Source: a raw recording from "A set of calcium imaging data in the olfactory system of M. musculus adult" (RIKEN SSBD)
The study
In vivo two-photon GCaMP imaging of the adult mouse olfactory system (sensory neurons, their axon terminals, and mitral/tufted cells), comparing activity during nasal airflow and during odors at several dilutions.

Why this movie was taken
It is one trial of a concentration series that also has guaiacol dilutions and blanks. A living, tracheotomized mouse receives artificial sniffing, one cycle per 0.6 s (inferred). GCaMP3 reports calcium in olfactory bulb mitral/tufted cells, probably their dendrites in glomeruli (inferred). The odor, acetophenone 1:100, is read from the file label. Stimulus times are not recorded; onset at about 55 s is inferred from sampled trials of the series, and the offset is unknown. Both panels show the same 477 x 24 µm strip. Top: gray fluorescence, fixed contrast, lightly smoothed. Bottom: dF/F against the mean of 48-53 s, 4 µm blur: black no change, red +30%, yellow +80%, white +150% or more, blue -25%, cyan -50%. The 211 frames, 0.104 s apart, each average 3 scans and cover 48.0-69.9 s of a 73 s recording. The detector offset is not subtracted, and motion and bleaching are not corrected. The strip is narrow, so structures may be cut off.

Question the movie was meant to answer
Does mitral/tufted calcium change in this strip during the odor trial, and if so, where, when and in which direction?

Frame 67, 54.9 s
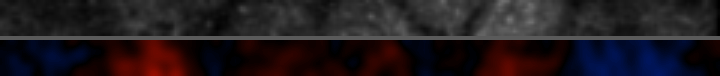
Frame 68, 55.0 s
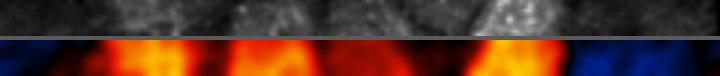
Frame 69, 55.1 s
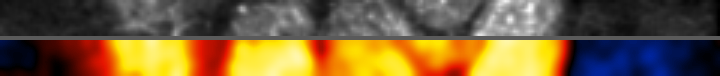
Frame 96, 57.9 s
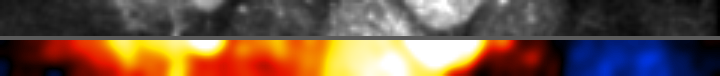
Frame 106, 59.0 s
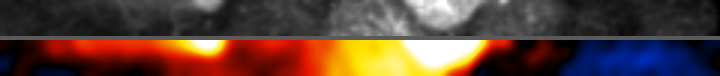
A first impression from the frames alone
A sniff-following neuropil loses both its level and its rhythm for 6 s while its neighbours are strongly excited. Frames: calcium sits at about -10% by 55.1 s and about -11 to -14% until 60.9 s, and the 0.6 s resting pulses disappear. The depth does not follow the fading of the brightest or mid-strip glomeruli, nor the sniff pulses of the small one. Known: odors can recruit bulbar inhibition and can also directly suppress some sensory neurons. Inference: the channel could be shunted tonically within the bulb, or acetophenone could silence the airflow response already in its sensory neurons. Loss of rhythm together with level is what a silenced input would give, so bulbar inhibition is not the only good reading. A change in nasal airflow during the odor epoch is a third option, because the blank trial shows a weaker dip here.

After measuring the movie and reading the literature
An odor silences one glomerular zone's sniff rhythm
In the one acetophenone trial available, a patch of mouse olfactory bulb that normally pulses with every artificial sniff went nearly flat for six seconds, as if its sniff-driven input had been switched off, and it restarted within a single sniff; a no-odor trial showed a weaker version in the same patch.

First the limits. This is one zone in one acetophenone trial. No repeat, dilution, sensory-terminal recording, drug or nasal pressure trace was available, and a blank shows a weaker dip in the same place. The cause is untested.

What is seen is clear. The dim zone at the right pulses with each 0.6 s artificial sniff. At about 55 s it falls and goes nearly flat; at about 61 s it restarts with a full pulse. Level drops 27% in the gray panel and about 11% in the color panel, where the detector offset dilutes it. Rhythm falls by about 85% in both panels. No cycle well outside the odor period is as flat. The texture stays in register and no pixel in the zone is clipped during odor. Averaging three scans cannot erase a rhythm only during odor, and smoothing cannot move neighbour light into a decrease.

The first reader listed loss of level and of rhythm separately. They look like one change. Cycle amplitude and mean fall together, also within the blank's graded dip (r 0.77), and the pixels that lose most are those most sniff-modulated (partial r 0.86). Switching off sniff-driven excitation would do this. One measurement is less tidy: onset decay is somewhat faster than after ordinary sniffs (0.29 against 0.36 s), so added inhibition is not excluded.

Sniffing did not stop: the bright and g3 glomeruli keep pulsing. Adaptation is unlikely, because no rise comes first, and because g3 and g4, which were excited, stay without rhythm for more than 8 s after the odor while this zone restarts at once.

Where the drive is cut is inference. A restart while the brightest glomerulus is still high slightly favours the sensory neurons (45%) over bulbar inhibition (40%). The first reader's argument from constant depth is weak, because a signal at its floor cannot go lower.

Other trials narrow the claim. Guaiacol excites this zone in 3 of 3 trials, though it is low afterwards in the weakest dilution. The g4 glomerulus partly loses rhythm under guaiacol, clearly in 2 of 3. In the blank the zone sinks to about -20% and its pulses shrink by about 40% before a step back. Most rhythm elsewhere persists, so residual odor is plausible and a small flow change is not excluded.

The source paper could not be read. The nearest opened paper, PMC8059884, already links odor-suppressed mitral/tufted calcium to reduced glutamate input. What remains new is one example of a zone whose no-odor sniff rhythm is almost erased and promptly restored.

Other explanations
1. Inhibition within the bulb, 40%. For: neighbours are strongly excited; g4 partly loses rhythm under guaiacol when others are excited; onset decay slightly faster than ordinary. Against: no strong relation to visible glomeruli (r -0.33 g4, 0.04 g3, 0.11 bright), though the floor limits this test; restart while the bright glomerulus stays high. Glomeruli outside the strip are unseen.
2. Reduced nasal airflow, under 5%. Against: bright and g3 keep 0.6 s pulses in odor (0.27, 0.30); in the blank, left zone, g2 and g4 keep most of their rhythm while R loses about 40%. Some left-zone 1.2 s ranges in the blank do dip (0.22-0.26 against about 0.35), so a small flow change is not excluded. Nasal pressure was not recorded.
3. Focus or lateral shift, under 2%: texture r=0.92, shift near zero; a reversible shift would not follow the sniff map.
4. Display, clipping or averaging, under 2%: both panels agree and there are no zero pixels in R during odor.
5. Adaptation after brief excitation, under 5%: no rise precedes the fall; g3 and g4, which were excited, stay without rhythm for more than 8 s after odor.
6. Residual odor or a valve step in the odor line. Explains the blank dip (g1, strongly driven by acetophenone, rose about 15% in the same 6 s) but not the near-complete silence seen only with acetophenone. Residual acetophenone would unite the two; untested.

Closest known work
PMC8059884 (opened): nearest. Glutamate and mitral/tufted calcium imaged together; suppressed calcium was nearly always accompanied by suppressed glutamate, read as reduced excitatory drive, with receptor-level inhibition as one option. Same: odor-suppressed glomeruli, artificial inhalation. Against a simple reading: in its anesthetized mice, suppression was more frequent in calcium (1.8%) than in glutamate (0.7%). Left as new here: a near-complete, reversible loss of the no-odor sniff rhythm in one zone, in one trial.
PMC6597857 (opened): odor-evoked suppression of mitral/tufted cells under artificial inhalation; notes more suppression at 2 Hz (Economo 2016). Differs: phasic, single cells.
PMC11908152 (opened): suppressed mitral/tufted glomeruli, acetophenone in the odor set, explained by inhibition between glomeruli. Differs: awake; no sniff-rhythm measure in parts read.
PMC7335155 (opened): antagonism in sensory neurons; inhibitory responses easier to see in glomeruli than cell bodies. Differs: sensory neurons, mixtures.
PMC13116878 (opened): basal glomerular activity depends on spontaneous and airflow-driven sensory firing. Differs: no matching odor silencing in parts read.
PMC7378796, PMC3610170 (opened): sniff-locked mitral/tufted calcium.
Not readable: Economo 2016 PMC6474342, Xu 2020 PMC7443284. Inagaki 2020 known only through citations.

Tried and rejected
Focus or lateral shift, duplicated frames, clipping. Complete airflow loss. Depth following visible neighbours: weak correlations, limited by the floor. Brightness alone explaining the map match: partial correlation still 0.86. 'The blank is clean': rejected; graded dip. 'Decay is identical to ordinary sniffs': rejected; somewhat faster (0.29 against median 0.36 s). 'Guaiacol silences g4 in 3 of 3': narrowed to 2 of 3.

